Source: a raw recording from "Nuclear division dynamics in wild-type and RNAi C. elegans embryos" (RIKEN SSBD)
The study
A collection of 3D time-lapse recordings of early C. elegans embryos, either wild type (N2) or with one gene silenced by RNAi, made to measure nuclear division dynamics. This is one recording of many and was not chosen for what it shows; it may be uneventful.

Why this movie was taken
It records one embryo after RNAi of mcm-5 (R10E4.4), a gene generally known to encode a subunit of the MCM complex used in DNA replication. Imaging is label-free DIC, so there is no fluorescent marker; grey levels reflect optical gradients, not the amount of any molecule. The six panels are six focal planes of the same embryo, 3.5 µm apart, in reading order, so a nucleus can pass from one panel to the next. There are 180 frames, 40 s apart, from 0 to 119.3 min of recording; time since fertilisation is not recorded. Scale 0.158 µm per pixel. Anterior is not marked. Each frame was shrunk and divided by its median brightness, so overall brightness changes are not informative. Twenty frames are missing and appear black. Material between or outside the six planes is not seen. The strength of the silencing is not stated, and no control is in this file.

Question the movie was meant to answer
When and where do the nuclei and cells divide in an embryo after mcm-5 RNAi, and how do the nuclei look and move over time?

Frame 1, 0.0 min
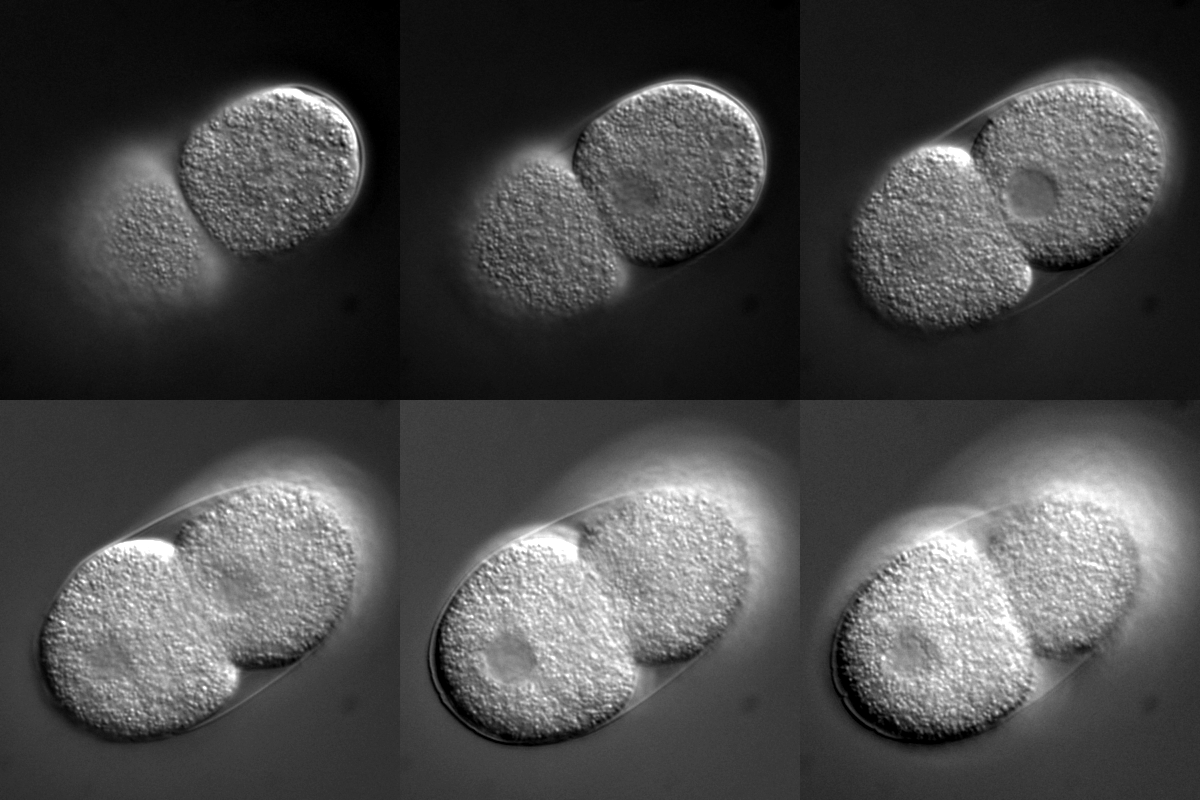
This is most likely a one-cell C. elegans zygote during pronuclear migration, folded by a very deep pseudocleft. Before the egg and sperm pronuclei meet, anterior actomyosin contracts while the posterior cortex relaxes, and the border between the two domains pinches in as a transient furrow. Here that furrow nearly divides the granular cytoplasm, but the halves are similar in size, whereas a normal first division gives a clearly larger AB and smaller P1. The embryo also lies tilted through the focal planes, and a two-cell stage cannot be excluded from one frame.

Each half holds one smooth, round nucleus, visible because the nuclear envelope keeps yolk granules out. One lies close to the neck; the other is deeper and nearer the middle of its half. I see no spindle.

The experiment probes DNA replication. MCM-5 belongs to the MCM2–7 helicase, which is loaded at origins and unwinds DNA. In other work, replication defects in these embryos activate an ATR-dependent checkpoint that delays P1 more than AB (PMC5058509), and depleting another MCM subunit leaves massive chromatin bridges at anaphase (PMC4521082). DIC cannot show DNA directly, so nuclear size, shape and number, and division timing, will be the readouts. Nothing here is yet clearly abnormal, although the pronuclear S phase could already be impaired.

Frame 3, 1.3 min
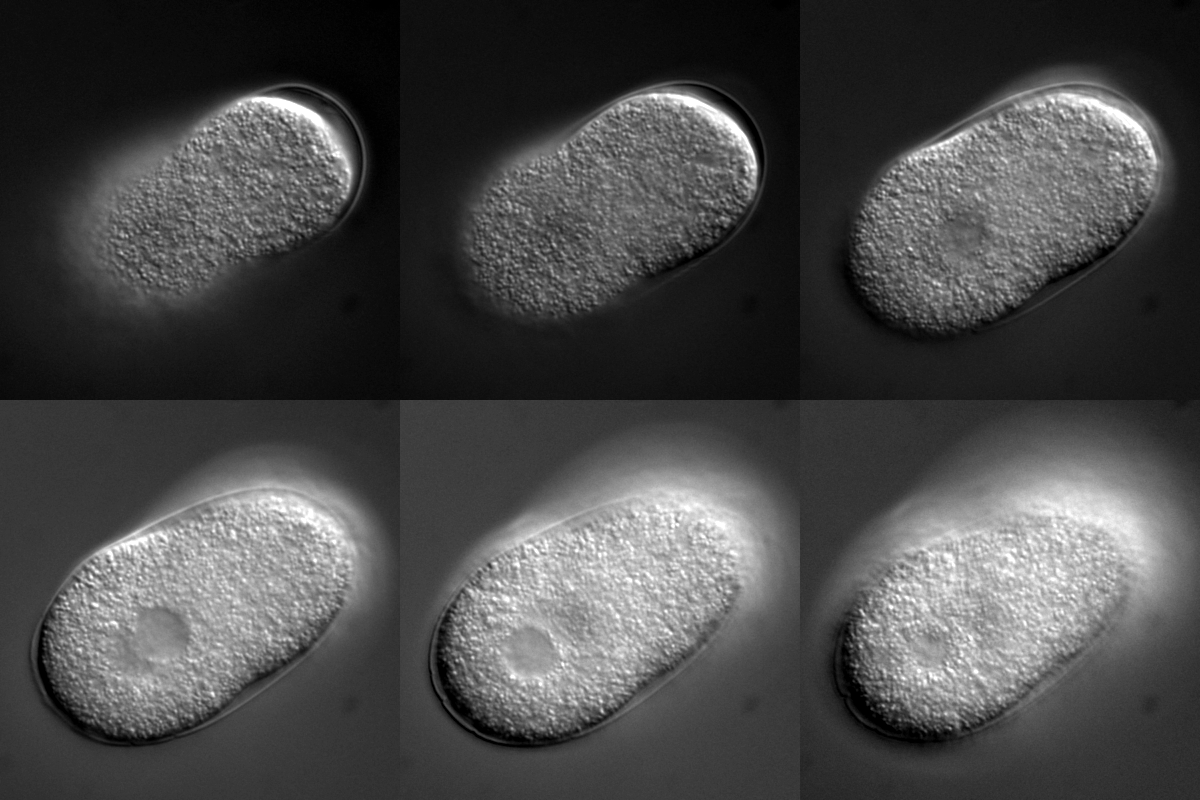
The egg and sperm pronuclei meet. One pronucleus travels about 13 µm through the cleft region into the opposite half within the first 40 s, roughly 20 µm/min, then nearly stops beside its partner, which shifts only 2–3 µm to meet it. That free passage shows one continuous cytoplasm, so the embryo is a one-cell zygote and its furrow a pseudocleft. In wild type, dynein pulls the maternal pronucleus along microtubules from the sperm centrosomes in this way. That makes the traveller probably maternal, its starting half anterior, and the meeting half posterior.

The pseudocleft flattens almost completely by 1.3 min, as expected when anterior actomyosin contractility relaxes. Failed cytokinesis would also erase a furrow, but it explains the directed meeting less well.

Both pronuclei remain round with intact envelopes. Pronuclear DNA is normally replicated before this migration, followed by a G2-like phase (PMC5058509), so any replication fault has probably already arisen, although nothing yet shows a defect. The time from meeting to envelope breakdown will be a useful readout of mcm-5 loss.

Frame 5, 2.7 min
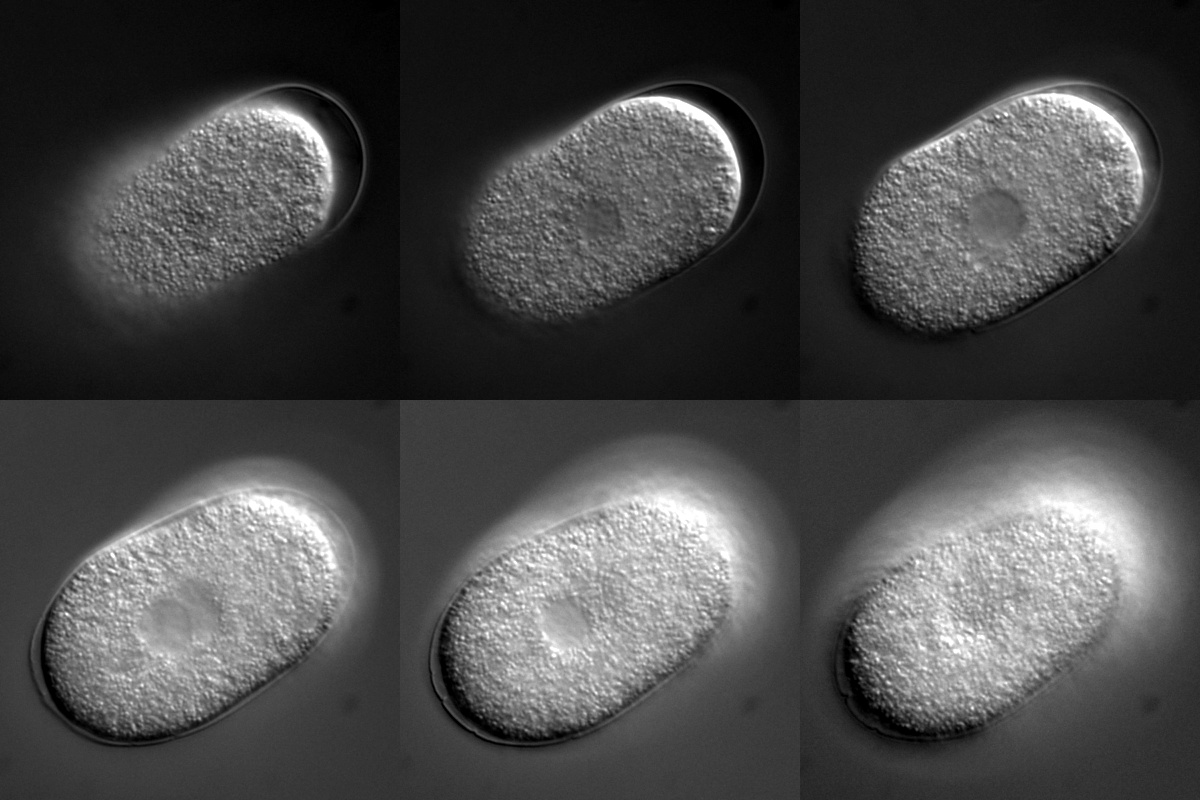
The two pronuclei are now centring as a pair. Both move about 7 µm from the presumed posterior half toward the middle of the zygote, and both also rise by roughly one focal plane. They stay closely apposed, so this looks like transport of the whole pronuclear complex. In wild type, dynein pulling on the asters' microtubules centres the complex and turns it so the centrosomes line up with the long axis. The pair's orientation changes only modestly, and the centrosomes are not clear enough here to show that alignment. The direction supports the earlier anterior-posterior guess.

The remaining shallow pseudocleft largely fills out, and the anterior surface withdraws 2–3 µm from the eggshell. Continuing cortical relaxation and rounding probably redistribute the cytoplasm this way.

Both pronuclei remain round, smooth and granule-free, so their envelopes have not visibly broken down. Centration depends on microtubules and can proceed whether or not replication is complete, so it does not test MCM-5 function.

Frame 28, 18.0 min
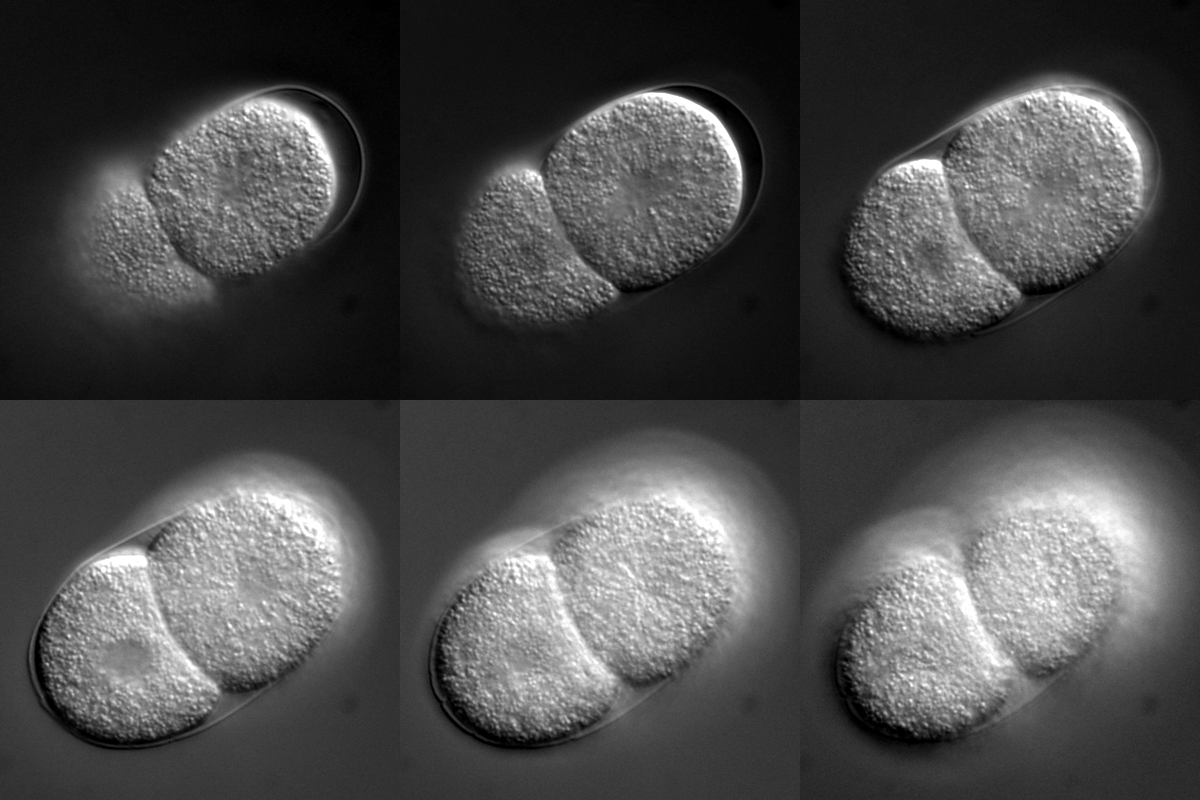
The zygote completes its first division, and its daughters soon look abnormal. By 5.3 min the pronuclear outlines have blurred near the cell centre, about 4 min after meeting, fitting mitotic entry. A furrow bites in at 8.7–9.3 min, and by 10.7 min a full boundary separates a larger AB from a smaller, presumed posterior P1. Polarity and cytokinesis have largely worked.

From 12.7 min small, indistinct nuclear regions face each other across the boundary, which carries a sharp indentation between them until about 16 min. In wild type both daughter nuclei also re-form near this contact, but they become round and rimmed within a few minutes and the boundary stays smooth. A bridge of under-replicated DNA tethering the nuclei while cytokinesis went ahead would explain the pinched contact; mcm-7 depletion produces massive anaphase bridges that cytokinesis cuts (PMC4521082). DIC cannot show the DNA itself.

By 18.0 min P1's nuclear region lies more centrally and is clearing, so any tether has probably yielded. AB has rounded and bulges into P1, with granules radiating from a hazy area. Wild-type AB holds a large, clear nucleus by this stage; here none is resolved, so AB has probably failed to rebuild a normal one. Its cell-cycle stage cannot be read.

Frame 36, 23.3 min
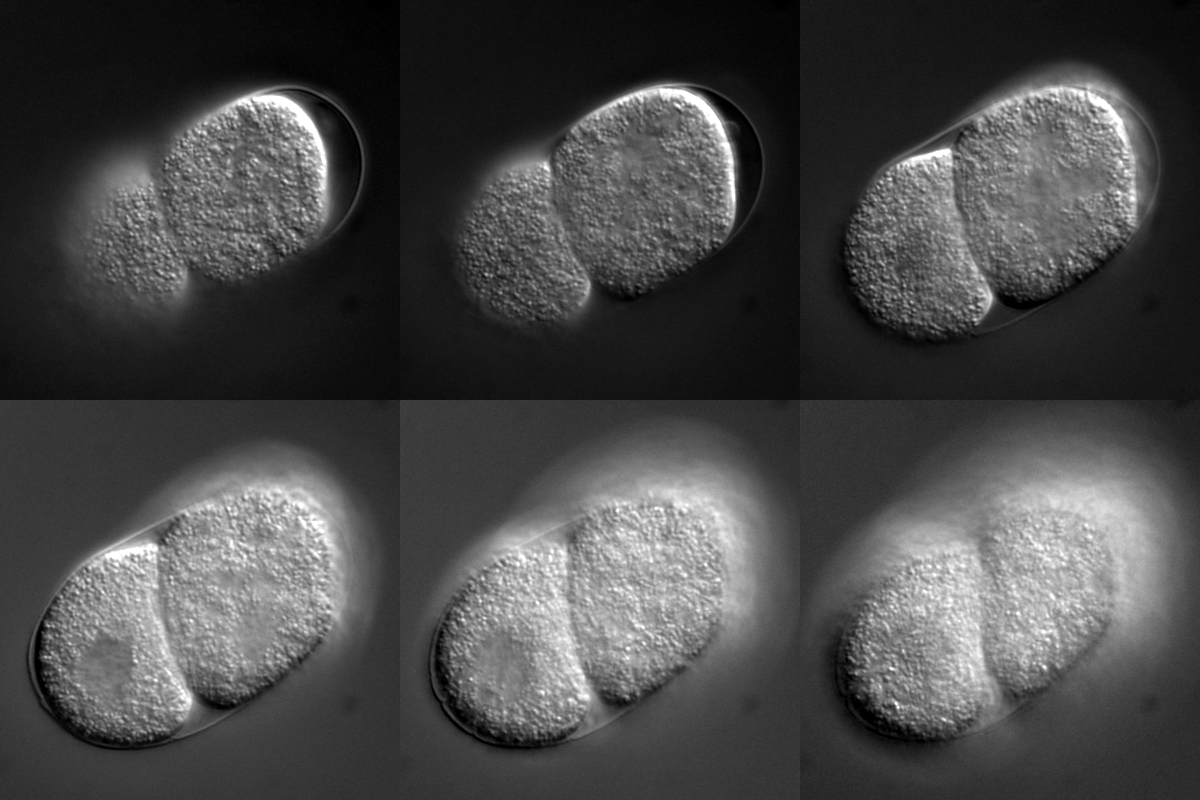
AB now appears to enter anaphase while P1 stays behind. AB remains round for most of the interval, then between 22.7 and 23.3 min it quickly flattens on its anterior side and against P1, lengthening across the embryo's long axis. Its bulge into P1 largely straightens. Granule-poor areas lie toward opposite sides of AB at somewhat different depths, probably marking the poles of a tilted, transverse spindle, the normal AB orientation. In wild type, separating asters reduce cortical tension at the poles and the spindle midzone promotes a furrow between them; no furrow is clear here yet. The elongation supports the earlier view that AB had begun mitosis.

P1 keeps a hazy central granule-poor region, probably its nucleus, and shows no elongation or furrow. Wild-type P1 also lags, and its delay cannot yet be measured. A checkpoint response to poor replication would lengthen it, so P1's division time is the key readout. Anaphase in AB would not prove that its DNA was fully copied.

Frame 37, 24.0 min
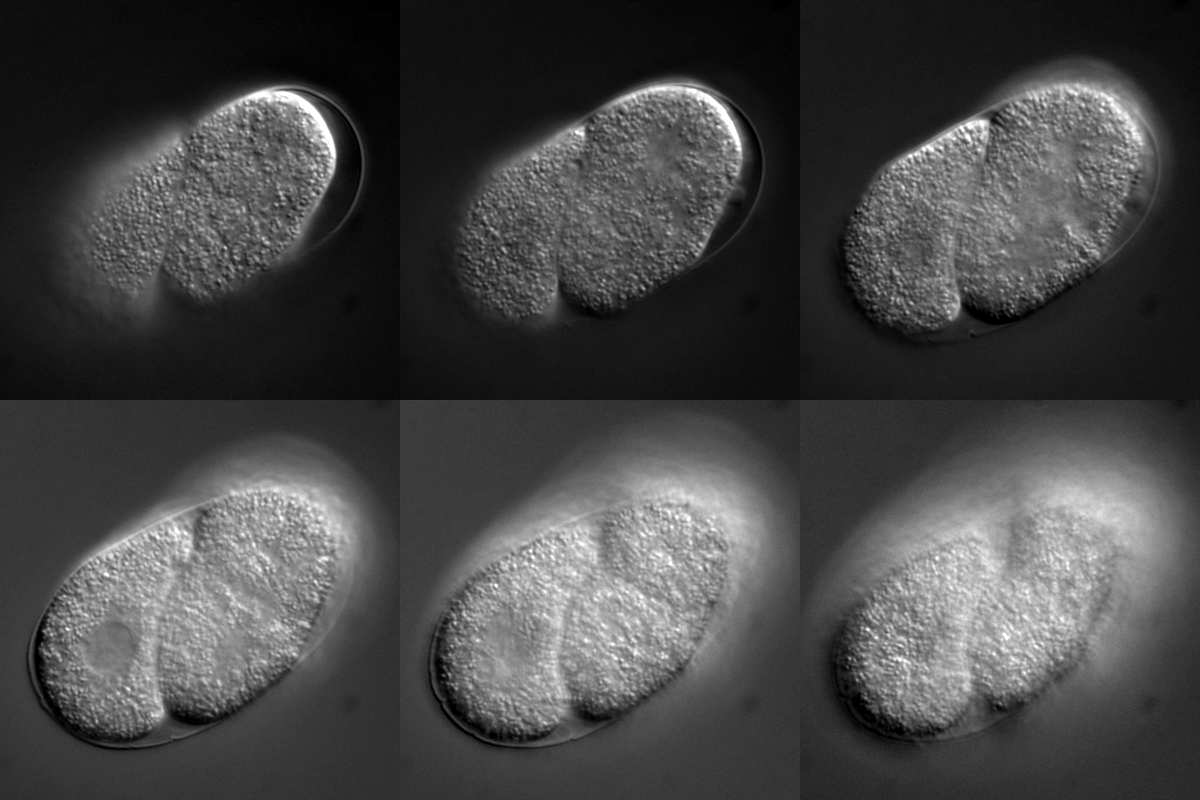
AB is lengthening through anaphase, and its axis now swings from across the embryo to oblique. In just 40 s one end of AB pushes toward the anterior pole, partly filling the space there, while the other slides posteriorly along the eggshell. The AB-P1 boundary tilts the opposite way, and P1 spreads forward on the side AB vacates. In wild type, spindle elongation confined by the shell produces this skew: the posteriorly displaced daughter becomes ABp, marking dorsal, and the anterior one ABa. That assignment is tentative here. Granule-poor areas now lie farther apart, and an arc across AB in deeper planes is probably an early furrow, though its ingression is incomplete.

P1 still contains a compact, round granule-poor region, probably an intact nucleus, with no spindle. That alone is not yet late: wild-type P1 can still hold its nucleus as AB enters anaphase and loses it within about a minute. How long this nucleus now persists will therefore measure any extra lag, as a replication checkpoint after MCM-5 loss would predict.

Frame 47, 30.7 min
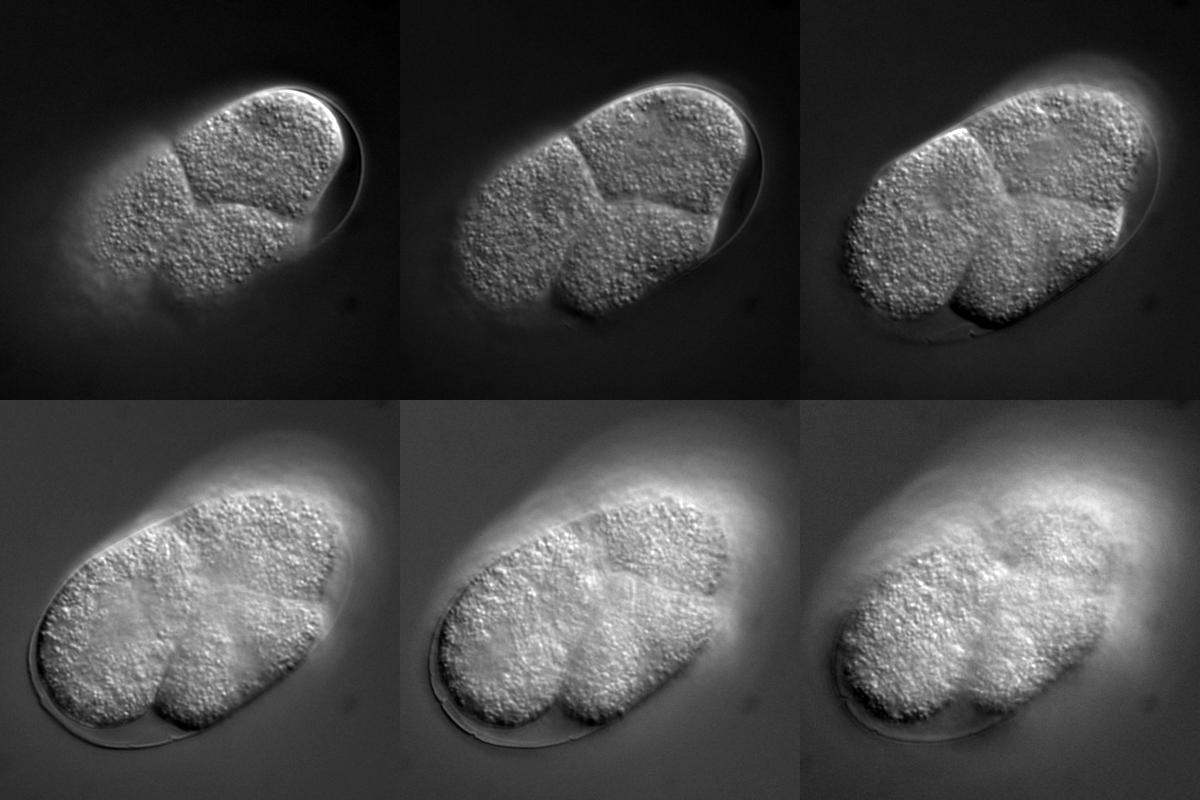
AB completes cytokinesis while P1 is only now entering mitosis, so the lag between the sisters is long. By 25.3 min the furrow has cut deeply between two rounded AB daughters. From 27.3 min they flatten against each other and P1, and by 30.7 min a long, smooth boundary separates them. Cortical tension probably falls after division, letting adhesion spread the contacts. Only hazy granule-poor areas are visible in these daughters about 6 min after furrowing, when wild-type ABa and ABp already hold round, clear nuclei, so nuclear re-formation looks impaired again.

P1's round, clear nucleus persists through 27.3 min, then loses its edge by 28.7 min, leaving a diffuse granule-poor zone that suggests envelope breakdown. That is about 4–5 min after AB's anaphase; wild-type P1 breaks down within about a minute of that stage. The delay strengthens the case for a checkpoint response to poor replication after MCM-5 loss, although DIC cannot show the checkpoint. P1 has no furrow yet, so the embryo has three cells.

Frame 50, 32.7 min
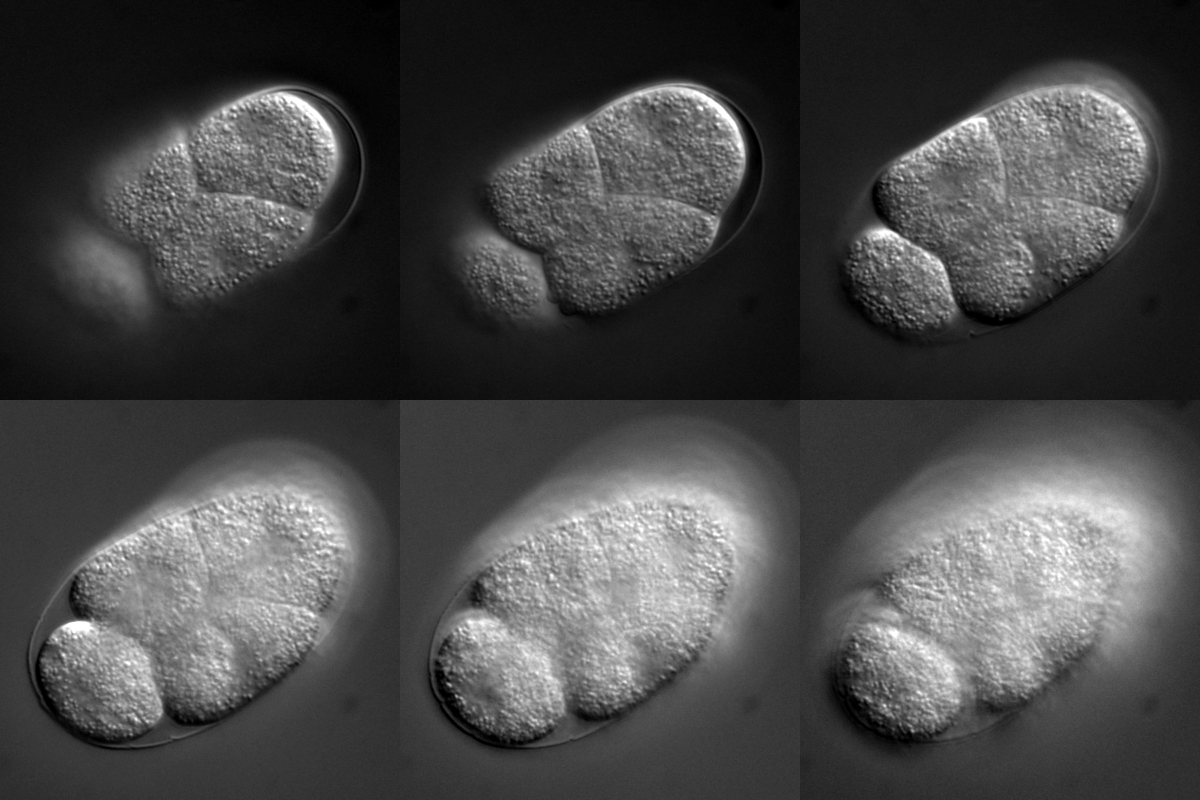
P1 divides, bringing the embryo to four cells about 7–8 min after AB's furrow formed. P1 is still unfurrowed at 31.3 min, is deeply constricted at 32.0 min, and by 32.7 min a full boundary separates its daughters. The actomyosin ring thus closes within roughly 80 s, so once P1 enters mitosis its division machinery works; the delay came before envelope breakdown. Wild-type P1 trails AB by only about two minutes, so this long lag is the strongest support yet for a replication checkpoint response to MCM-5 loss.

The furrow cuts off a compact cell at the posterior pole, probably P2, from a larger sister touching the AB daughters, probably EMS. P1 has therefore probably kept its polarity. P2 rounds up, presumably under high cortical tension, leaving clefts beside its neighbours. EMS contains a hazy granule-poor area, but I see no clearly re-formed nucleus in either daughter. The EMS–ABp border is now indistinct, so exact contacts remain uncertain.

